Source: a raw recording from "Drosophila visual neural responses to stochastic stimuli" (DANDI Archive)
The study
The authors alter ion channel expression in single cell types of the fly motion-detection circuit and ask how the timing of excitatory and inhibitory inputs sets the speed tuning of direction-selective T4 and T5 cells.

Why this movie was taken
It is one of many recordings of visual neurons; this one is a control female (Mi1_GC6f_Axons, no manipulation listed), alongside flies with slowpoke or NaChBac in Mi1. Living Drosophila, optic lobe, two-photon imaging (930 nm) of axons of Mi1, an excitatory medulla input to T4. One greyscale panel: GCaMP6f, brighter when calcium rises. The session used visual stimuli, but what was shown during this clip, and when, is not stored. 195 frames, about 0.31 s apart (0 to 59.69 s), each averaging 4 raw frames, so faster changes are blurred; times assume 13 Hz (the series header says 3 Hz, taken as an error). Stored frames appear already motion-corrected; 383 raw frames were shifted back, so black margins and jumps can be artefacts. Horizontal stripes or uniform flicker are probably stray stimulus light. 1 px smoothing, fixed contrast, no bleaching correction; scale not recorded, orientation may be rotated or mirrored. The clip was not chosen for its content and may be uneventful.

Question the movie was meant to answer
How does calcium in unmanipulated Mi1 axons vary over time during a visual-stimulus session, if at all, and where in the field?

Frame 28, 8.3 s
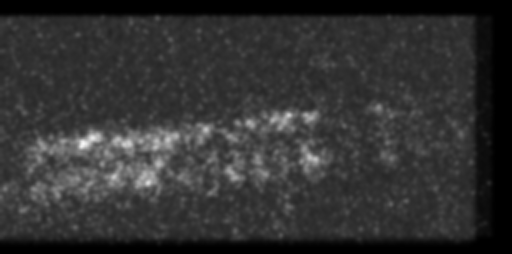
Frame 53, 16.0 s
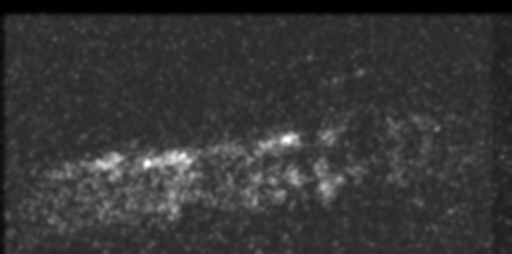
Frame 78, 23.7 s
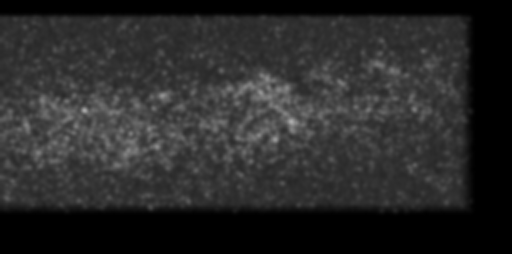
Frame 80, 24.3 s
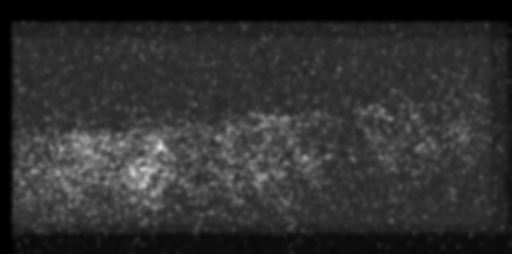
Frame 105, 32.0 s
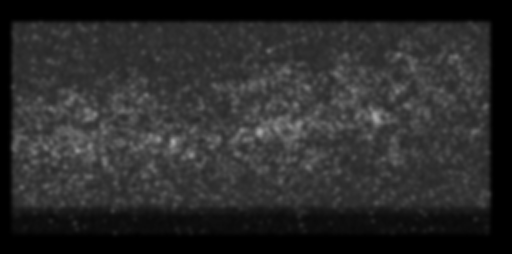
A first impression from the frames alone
One column holds high calcium for over four seconds while its neighbours stay dim. Seen: between 18.5 and 19.1 s the upper boutons, lower arbor and linking process of one column brighten together. They stay bright to about 23.1 s while the array holds its position and adjacent columns remain dim. The same site is bright again at 24.6 s and from 26.2 to 28.0 s. Established: GCaMP6f after a brief transient decays within about a second, and Mi1 terminals in M9/10 show a peak and plateau to prolonged flashes (PMC6845231). Inference: the input to this column was sustained or repeated, or its calcium cleared slowly. A column this isolated is notable if the stimulus covered many columns. Saturated pixels hide whether a peak and plateau are present.

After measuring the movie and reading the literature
One fly visual column stays bright five seconds
In one recording of an unmanipulated fly, one small group of Mi1 nerve endings roughly doubled in calcium brightness for about five seconds or longer while its neighbours stayed dim, seen once only, and without the stimulus record its cause is untested.

What drove this event cannot be tested: the stimulus record for the clip is missing, and there is no second colour or depth stack. What follows separates what is seen from what is inferred.

Mi1 cells carry light-increment signals, one cell per visual column, to the T4 motion detectors. Seen, once, in one control fly: one site, two adjacent tiles of ten along the row, switches on at about 18.8 s. Upper boutons, lower arbor and the slanting process between them brighten together, as one axon or a tight group would. Brightness about doubles in both bands while columns on either side stay level or dip. It lasts at least 16 frames, about 4.9 s; no other tile in the row shows an isolated run longer than 8 frames. The end is lost when the brain leaves the focal plane.

Corrections to the first reading: the later brightening is shared with other columns, and the array jitters sideways by up to 22 pixels early on. When alignment returns to baseline at frames 73-76 the site is just as bright, so sideways movement does not explain it; a local depth change is unlikely but not excluded. Averaging four raw frames and smoothing blur fast changes but cannot create five seconds of brightness at one site; fast flicker could look like a plateau. Moving frames back affects shifts, not one column's brightness. Excerpting hides whether the site repeats outside this minute, and saturation only understates the peak.

Inferred: sustained or repeated local visual input. Mi1 terminals show a peak and plateau through five seconds of light (PMC6845231; PMC13211874). Three of five other movies, all with channel manipulations, cycle clearly at about 10 s, so blocks near 5 s are plausible. Against this, the event falls in the trough of the other columns' cycle here; that cycle is not significant (p = 0.067), so it neither supports private activity nor excludes it. Slow clearance fits poorly because the trace re-rises, but one of three other peaks at the site also fell slowly (five frames).

None of five other movies shows an equally long episode with dim neighbours. One slowpoke fly reached 17 frames by the same run measure, at an image-edge tile, but its whole array was active then. One control has a shorter isolated case.

The paper could not be opened. Against PMC6845231, all that is left as new is that a single isolated column does this once under an unknown stimulus. Aligning raw traces with the stimulus log would settle it.

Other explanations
1. Activity private to the column, not set by the stimulus (about 20%). For: trough placement, not significant. Test needed: stimulus log, not available.
2. Depth or lateral movement brings a bright axon into plane (about 10%). For: 5-22 px jitter in f62-72; slightly lower similarity at f59-69, 0.78-0.86; no calcium-insensitive channel or z-stack, so the decisive test cannot be run. Against: f73-76 at baseline alignment equally bright, neighbours unchanged; the same process is faintly visible before and after.
3. Slow clearance after one brief transient (about 7%). Against: late re-rise, 22.9 at f69 to 27.7 at f73; other in-plane peaks at this site halved in 2 frames (f120) and 1 frame (f157), though 5 frames at f90. Three peaks only.
4. Processing (under 5%): averaging, projection, excerpting, saturation, stray light; background 9.8-10.2 with no step in f62-76.
The rest, about 4%: none of these.

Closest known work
Nearest: PMC6845231 (opened at passages): Mi1 GCaMP6f to 5 s full-field flashes, a transient that decays to a plateau within 2 s, including M9/10. Same: cell, indicator, terminals, plateau on this time scale. Differs: known full-field light, averages of many cells. Left as new: one isolated site, once, stimulus unknown.
PMC13211874 (opened at passages): Mi1 axon terminals, transient then plateau, back to baseline at light offset; local receptive fields from noise bars. Differs: averaged cells.
PMC6823504 (opened at passages): Mi1 with ArcLight and iGluSnFR, stochastic binary light (full-field stated for ArcLight), about 13 Hz. Differs: no sustained single-column calcium in passages read.
PMC8371135 (opened at passages): no matching Mi1 event in passages read.

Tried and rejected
- Depth/lateral artefact: aligned-frame test passed; no z-stack to settle it.
- Array-wide event: excess 22.9 over regression on others, residual SD 5.6; correlation 0.57 outside, -0.08 inside. The 15 event frames are one episode, so this is not a count of independent trials.
- 10 s cycle in this clip: came out against being relied on (p = 0.067).
- Claim that the fall at this site is always quick: narrowed; f90 took 5 frames to halve.
- Claim that no other movie reaches the run length: narrowed after other4 reached 17 frames, then shown to be in a shared response.
- Other3 tile excess of 0.76 at f169 by an averaged measure, level with one of the four main tile scores: the run is only 6 frames, and the trace has a normalising dip before it.
- 'Same site bright again, 26.2-28.0 s' as a private repeat: rejected.
- Stray light: none.
- First registration of other movies failed, redone.
- Positive control: crisp blocks found in other4 and other5.

